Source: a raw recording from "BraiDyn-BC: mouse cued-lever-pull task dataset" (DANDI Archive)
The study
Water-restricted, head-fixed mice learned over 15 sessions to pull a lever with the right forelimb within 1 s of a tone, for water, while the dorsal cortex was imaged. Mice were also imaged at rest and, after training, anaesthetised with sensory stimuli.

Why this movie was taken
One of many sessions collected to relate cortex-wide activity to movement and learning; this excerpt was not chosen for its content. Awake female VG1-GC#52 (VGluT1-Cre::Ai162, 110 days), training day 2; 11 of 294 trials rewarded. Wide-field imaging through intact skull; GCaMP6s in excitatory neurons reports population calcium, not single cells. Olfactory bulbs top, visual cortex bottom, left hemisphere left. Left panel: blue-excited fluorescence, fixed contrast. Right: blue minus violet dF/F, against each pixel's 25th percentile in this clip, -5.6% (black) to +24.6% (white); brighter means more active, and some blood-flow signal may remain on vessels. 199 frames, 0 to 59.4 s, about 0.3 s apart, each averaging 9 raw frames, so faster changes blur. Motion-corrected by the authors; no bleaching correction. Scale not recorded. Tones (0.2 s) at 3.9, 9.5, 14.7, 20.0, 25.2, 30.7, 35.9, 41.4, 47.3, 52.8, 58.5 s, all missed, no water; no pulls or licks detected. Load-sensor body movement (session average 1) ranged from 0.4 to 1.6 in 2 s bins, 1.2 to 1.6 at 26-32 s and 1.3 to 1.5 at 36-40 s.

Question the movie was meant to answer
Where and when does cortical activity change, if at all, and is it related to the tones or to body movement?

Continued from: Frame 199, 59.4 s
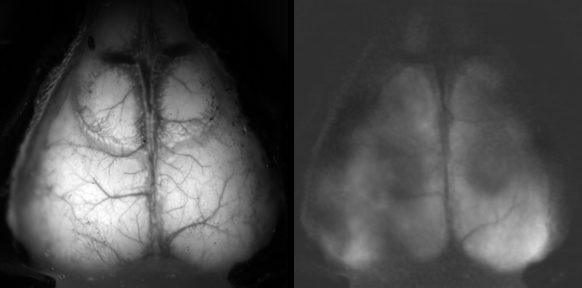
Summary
Excitatory neurons across dorsal cortex, reported by GCaMP6s, are linked by callosal, thalamic and neuromodulatory pathways. They alternated between regional patterns, cortex-wide bursts and low states, usually in both hemispheres. The broadest activations peaked at 6.0, 14.4, 19.5, 43.8–44.1, 51.0 and 56.1 s. Those at 6.0, 14.4 and 51.0 s ended within about 0.6 s, leaving troughs in somatosensory cortex (6.6 s) or much of cortex. The uncorrected fluorescence collapsed as fast, so blood-flow subtraction did not create this. Shared drive was probably withdrawn and inhibition recruited, though neither was measured. Widespread low states appeared near 2.4, 49.2 and 52.2 s.

Between these, activity shifted among frontal, visual–retrosplenial and probable limb or trunk somatosensory areas. The paired limb or trunk areas were most active from 26.4 to about 32.4 s, and again at 38.1–39.6 s. Visual cortex repeatedly dipped and then surged, most strongly at 43.8–44.1 s (about 24%), but stayed almost flat during the 36–40 s movement bout. At 59.4 s medial and posterior cortex were active again.

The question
Activity changed across nearly all dorsal cortex throughout the minute. No region gave a robust response across the eleven tones; the same measure readily found limb-area responses to lever pulls in two other sessions of this mouse. Visual dips near tones had usually begun before them. A one-frame visual jump coincided with the 52.8 s tone, but similar jumps needed none (6.0, 34.5 s). Limb areas rose slightly after most tones, but this was not reliable against shifted tone times. Auditory cortex lies at or beyond the edge, so a small response cannot be excluded.

Movement explains part of the activity. Limb or trunk calcium followed body movement (r = 0.65 over 2 s bins, above all 29 time-shifted comparisons), as in the other two sessions (0.90 and 0.77). Here the link rests on the two bouts: outside them it vanished (r = 0.10), and limb areas reached about 12% near 19.8 s and 7–10% at 43–45 s with movement at or below average. Mean cortical activity did not follow movement (r = 0.03), and large visual or retrosplenial bursts at 9.3, 34.5 and 44 s came when movement was low (0.4–0.7). Most of the bursting is therefore probably spontaneous or linked to unmeasured arousal, face or eye movement. Order and cause remain unresolved.

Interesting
1. Visual cortex dipped and then surged on both sides at 5.1–6.0, 18.6–19.2, 34.2–34.5 and 57.6–58.2 s, yet was nearly silent at 36–40 s. Release from inhibition, thalamic rebound, or eye or face movement could produce the surges. I am confident in the recurrence, not the mechanism. Spontaneous 5 Hz visual and retrosplenial oscillations occur in awake mice [PMC12894671] but would be blurred here. Faster imaging with pupil and face video and thalamic recordings would test it.

2. Posterior activation often bypassed the limb or trunk areas (34.5, 54.0, 58.2 s), although at other times they joined it (44.1 s) or were strongly active themselves (27.0 s). Separate inputs or local inhibition may gate them. I am moderately confident, as their identity is inferred. Sensory mapping in this mouse, limb tracking and interneuron imaging or silencing would help.

3. The olfactory bulbs rose slowly, often starting with a cortical burst and peaking as it collapsed (14.4–15.0, 19.5–20.7, 51.0–51.6 s). Their level followed body movement (r = 0.46 on the left; about 0.36–0.52 in the other two sessions), even outside the bouts, but barely rose in the second bout. Sniffing during small movements could explain this. Most of the apparent left bias arises because the dimmer right bulb is damped in the display. My confidence is moderate in the movement link and low in its cause. Nasal airflow recording and a calcium-insensitive fluorophore control would separate these.

